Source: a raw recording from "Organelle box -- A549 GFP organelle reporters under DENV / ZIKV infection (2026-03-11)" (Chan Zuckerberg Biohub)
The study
Live human lung adenocarcinoma A549 cells, each well carrying one GFP-tagged organelle marker (six in all), were imaged in 3D every 6 h on a spinning-disk confocal, in two uninfected wells, one Dengue-infected and one Zika-infected condition. With this marker there are 17 uninfected fields (wells A3, B3), 9 Dengue fields (C3) and 9 Zika fields (D3).

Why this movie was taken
It is one uninfected control field, from well B3, for comparison with infected wells; it was not chosen for what it shows. Left: GFP-tagged PNPLA2, a marker for lipid droplets, as a maximum projection that may not span the cells' whole depth, shown with gamma 0.7; the brightest parts can saturate. Right: label-free phase, one plane, reconstructed from brightfield. Scale 0.353 µm per pixel. There are only 4 frames, at 0, 6, 12 and 18 h after the first, so cells can move, divide or detach unseen between them. Contrast is fixed across the set; bleaching, drift and focus are uncorrected. Fields of one well may overlap. Machine-predicted nucleus and membrane channels are not shown.

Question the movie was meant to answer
In uninfected cells, how is the PNPLA2 signal distributed, and do it and the cells' number, shape or position change over 18 h?

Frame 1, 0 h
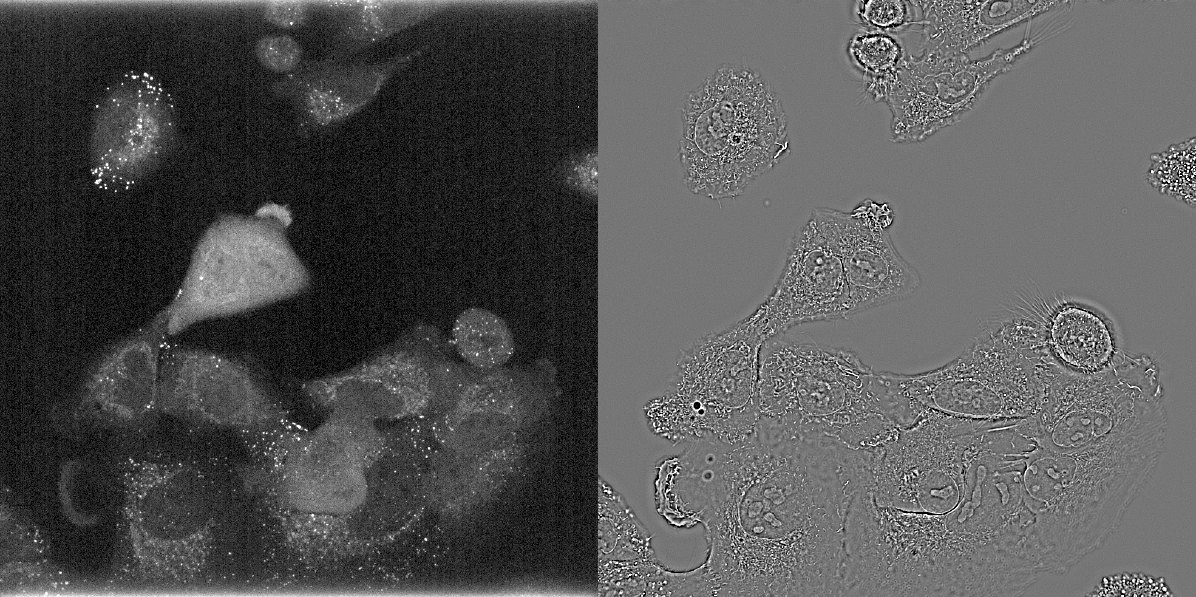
These are A549 lung adenocarcinoma cells, which store surplus fatty acids as triglyceride in lipid droplets budded from the ER. PNPLA2 (ATGL) is the lipase that takes the first fatty acid off that triglyceride. In other work its delivery to droplets needs GBF1 and COPI [PMC3138737], and ABHD5 activates it while G0S2 inhibits it [PMC6406896]. GFP puncta therefore probably mark PNPLA2-coated droplets, but they report where the enzyme is, not how fast it works. Dengue virus is known to draw on droplet lipid through autophagy [PMC3185800], so this uninfected field sets the baseline for drift over 18 h.

The cells are spread and subconfluent, covering about half the field, mostly joined in one patch beside open substrate. PNPLA2 varies strongly from cell to cell. Many cells carry small puncta around the nucleus or toward the edge, over a faint perinuclear haze that could be ER; an isolated cell concentrates bright puncta at two opposite ends and in a third group beside its nucleus. By contrast, a bright unit with two nuclei, divided by a line in phase, holds almost entirely diffuse signal. That signal fills the nuclei too, since it dips where phase shows nucleoli. A cell within the patch is also diffuse. Higher expression than droplets can bind, or few droplets, could explain this. One round cell held by retraction fibres at the patch edge is probably in mitosis, though detachment would look similar; two more rounded cells sit at the upper edge.

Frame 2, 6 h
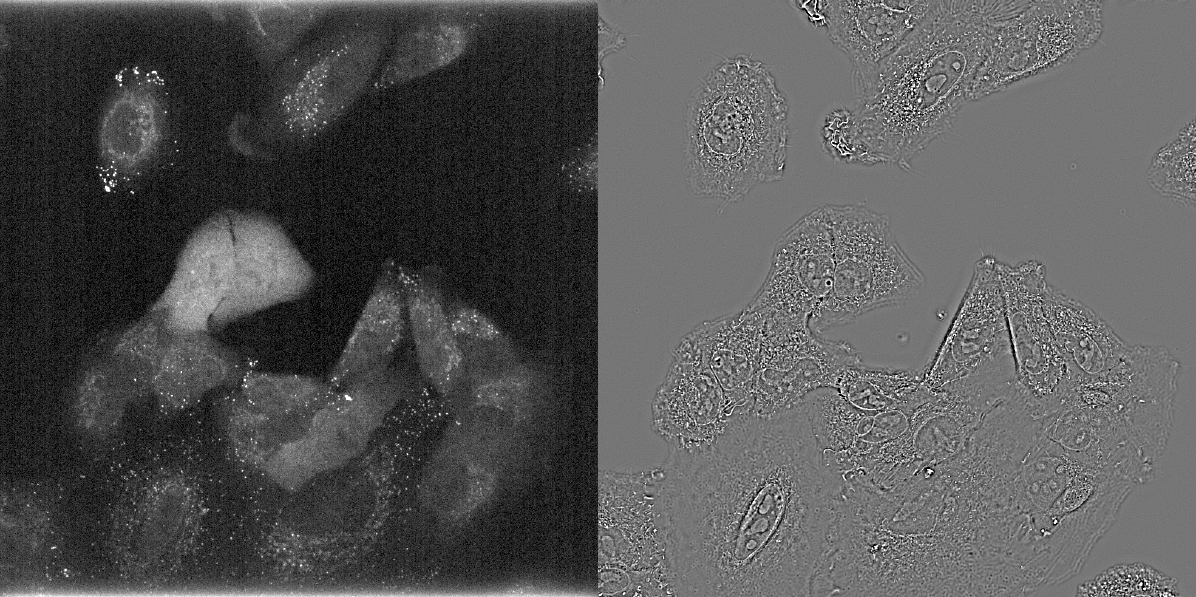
The cells kept moving and re-spreading over these 6 h, while their differences in PNPLA2 distribution largely held. The bright pair is still almost wholly diffuse, and a dark cleft now enters between its halves from both margins. This confirms two cells, and their matching brightness suggests sisters that inherited similar amounts of the fusion protein. The diffuse cell in the patch has changed shape but gained few puncta, so its pattern is not a brief state; excess enzyme over droplet surface still fits.

The isolated cell keeps bright clusters at both ends but has fewer puncta between them, with clearer signal around its nucleus. Droplets may have moved outward along microtubules or shrunk centrally; 6 h sampling cannot tell.

The round cell with retraction fibres is gone, and narrow, spread cells lie side by side nearby. They could be its daughters, which would support mitosis, but the division was not seen. The rounded cells at the upper edge have also probably re-spread. At the lower left, the patch has covered a bare notch.

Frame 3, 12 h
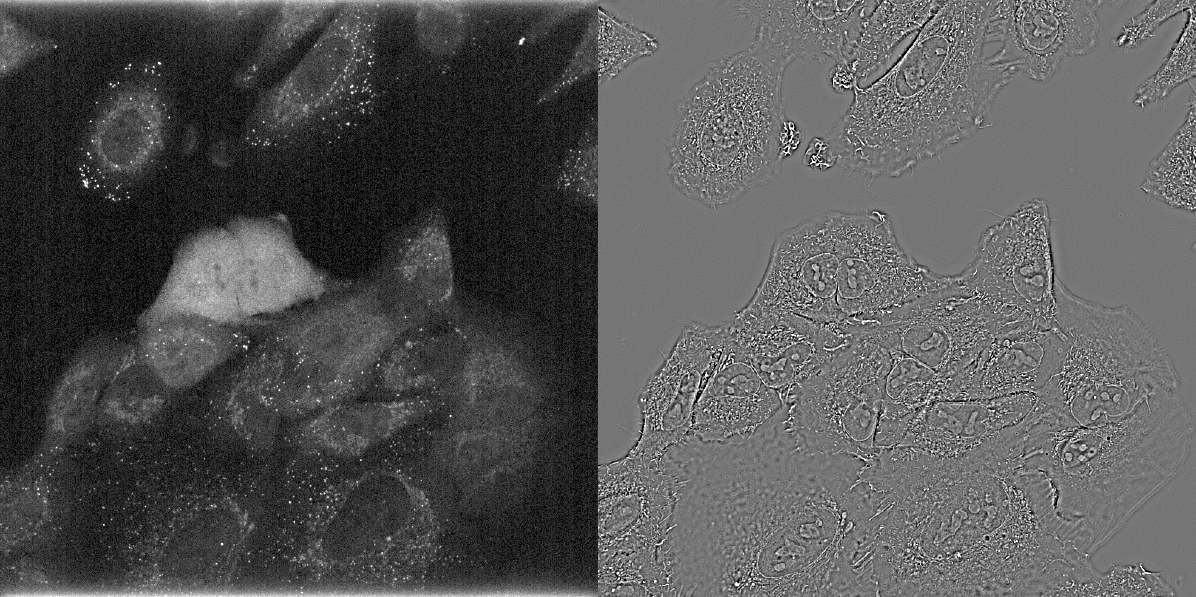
The patch filled most of its open bay over these 6 h: cells between the bright pair and the peaked cell opposite spread into it, leaving only a shallower notch at the free edge. Cell cover across the field rose from about 60% to 70%. Advance of free edges by crawling and re-forming contacts is the likely cause; any divisions were missed.

The bright pair remains diffuse, and its nuclei have come closer, about 15 to 12 µm between centres, across a much fainter boundary. Dark spots still match the nucleoli in phase, so the signal probably fills the nucleoplasm rather than just lying above or below it. Intact PNPLA2-GFP, at about 80 kDa, should enter nuclei slowly, since 40–60 kDa is the usual soft limit for passive entry [PMC9437005]. Cleaved or truncated GFP therefore joins excess enzyme as an explanation.

The diffuse cell in the patch cannot be followed with certainty; the likeliest candidate is dimmer, with some puncta over it, perhaps because it flattened. The isolated cell has spread, and its thin margin now appears to touch the upper group. The cluster at its upper end has thinned into separate puncta while the opposite end stays rich, with little change in total number, consistent with droplets redistributing inside a flatter cell. Small wrinkled bodies without visible nuclei sit on the thin margins of this cell and its upper neighbour; they are probably folded, ruffling lamella, though detached fragments are possible.

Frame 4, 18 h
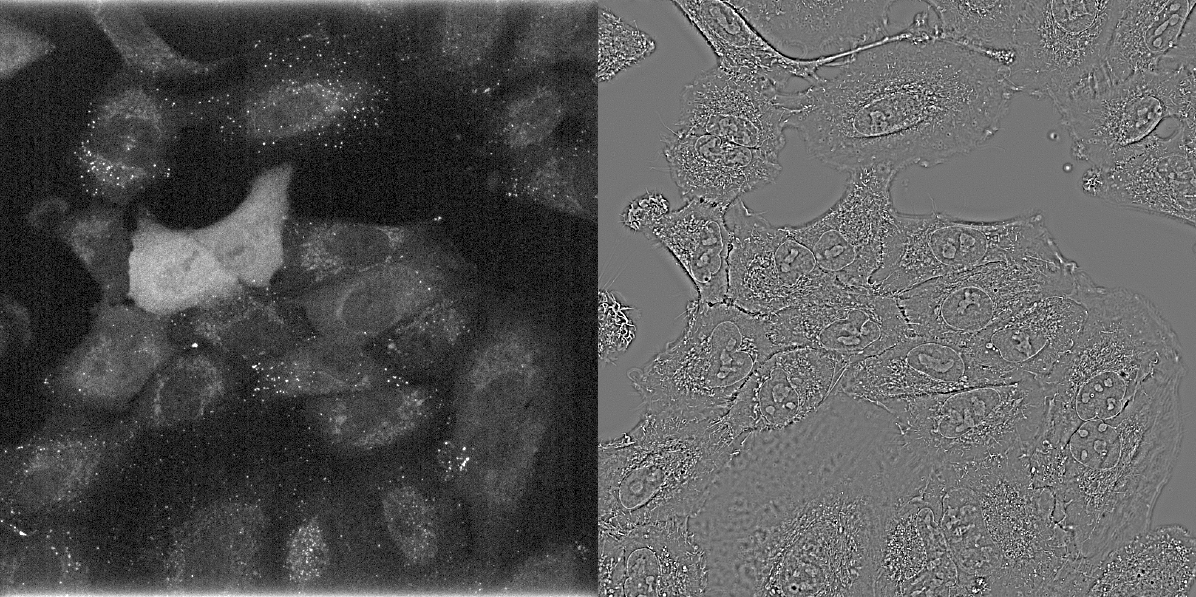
The separate groups of cells now join up, as cell cover rises from about 70% to 86% of the field: the formerly isolated cell touches both the patch and its upper neighbours, and one cell of the bright pair extends a tapered protrusion that meets the large cell above, leaving a concave free edge beside it. The pair stays in contact. Its nuclei are about 15 µm apart, no farther than at 0 h, so the cells are changing shape rather than separating. Their boundary is clear again, so its fading at 12 h was not fusion. One nucleus is now about a third brighter than the other, where they had nearly matched, perhaps through unequal thickness. Signal still fills both nuclei except the nucleoli, with almost no puncta. This stable state over 18 h fits a lasting difference in expression or GFP integrity better than a brief droplet response.

The formerly isolated cell's puncta now lie mainly on the side facing the patch, so dispersal did not simply continue. Phase shows two nuclei facing each other across a dark line, each roughly 60% of the area of the single nucleus at 12 h. An unseen division is therefore the likeliest reading, perhaps with most puncta passing to one daughter; a binucleate cell or an overlapping neighbour remains possible.

More cells occupy the upper right, through migration, unseen division or both. Across the field, PNPLA2 stays heterogeneous while cells move, with no clear shared shift toward puncta or diffuse signal.

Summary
A549 cells store fatty acids as triglyceride in lipid droplets, and PNPLA2 is the lipase that begins its breakdown. PNPLA2-GFP puncta probably mark enzyme on droplets, while diffuse signal marks enzyme elsewhere or free GFP; neither measures lipolysis.

At 0 h most cells carried puncta over a faint haze, while a bright pair held almost wholly diffuse signal, nuclei included, and an isolated cell had puncta clustered at two ends and beside its nucleus. By 6 h a rounded cell was gone and narrow cells lay nearby, consistent with an unseen division. By 12 h spreading cells had filled most of the patch's open bay, and one of the isolated cell's end clusters had thinned. By 18 h the separate groups had joined. One cell of the bright pair sent a protrusion to the cell above, but the pair stayed in contact, with a clear boundary and signal still filling both nuclei except the nucleoli. The isolated cell's puncta now lay mainly toward the patch, beside what look like two nuclei. Cells therefore rearranged extensively while differences in PNPLA2 distribution persisted, most securely in the pair.

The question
The movie answers this partly. PNPLA2 is heterogeneous in all four frames: most cells show puncta around the nucleus or toward the edge, and a few show mainly diffuse signal. Individual distributions change, most clearly in the isolated cell. Across the field I see no secure shared shift: at a fixed brightness the number of puncta changed little (about 500 to 590), so their density over the growing cell area fell by about a quarter, but with a threshold set by local noise it stayed flat. Flatter cells or bleaching could produce the fall. Shape and position change in every interval. Cell cover rose from about 53% to 60, 70 and 86%, and roughly 20 cells or nuclei at 0 h became about 28 at 18 h by eye; division, entry from outside and overlap cannot be separated. Cover also rose in the two other uninfected fields compared, one from each well, so this growth is not peculiar to this field, but three fields cannot define uninfected wells in general.

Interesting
1. The bright pair stays diffuse for 18 h, with signal in both nuclei. High inherited expression, few droplets or cleaved GFP could explain it. Bright, mainly diffuse cells also occur in both other uninfected fields compared, so it is not unique to this pair. I am confident of the pattern, but not the cause or sisterhood. Sorting bright cells for a GFP blot, staining neutral lipid and adding oleate would separate these.

2. The isolated cell's puncta sit at two ends and beside the nucleus at 0 h, mainly at the two ends at 6 h, more loosely at 12 h, then mainly on one side at 18 h, when two smaller nuclei appear. A missed division is now the likeliest cause of the last step; droplet transport or turnover could do the rest. I am moderately sure of the redistribution. Imaging every few minutes with a lipid dye and a nuclear marker, with and without nocodazole, would test it.

3. Large, flat cells low in the patch scatter fine puncta widely at 0, 6 and 12 h, while some smaller cells keep theirs nearer the nucleus. Droplet layout may follow cell spreading, or these cells may be polyploid or senescent. My confidence is low, because thickness affects a projection. Micropatterned cells, full-depth stacks, and DNA-content and senescence assays would help.

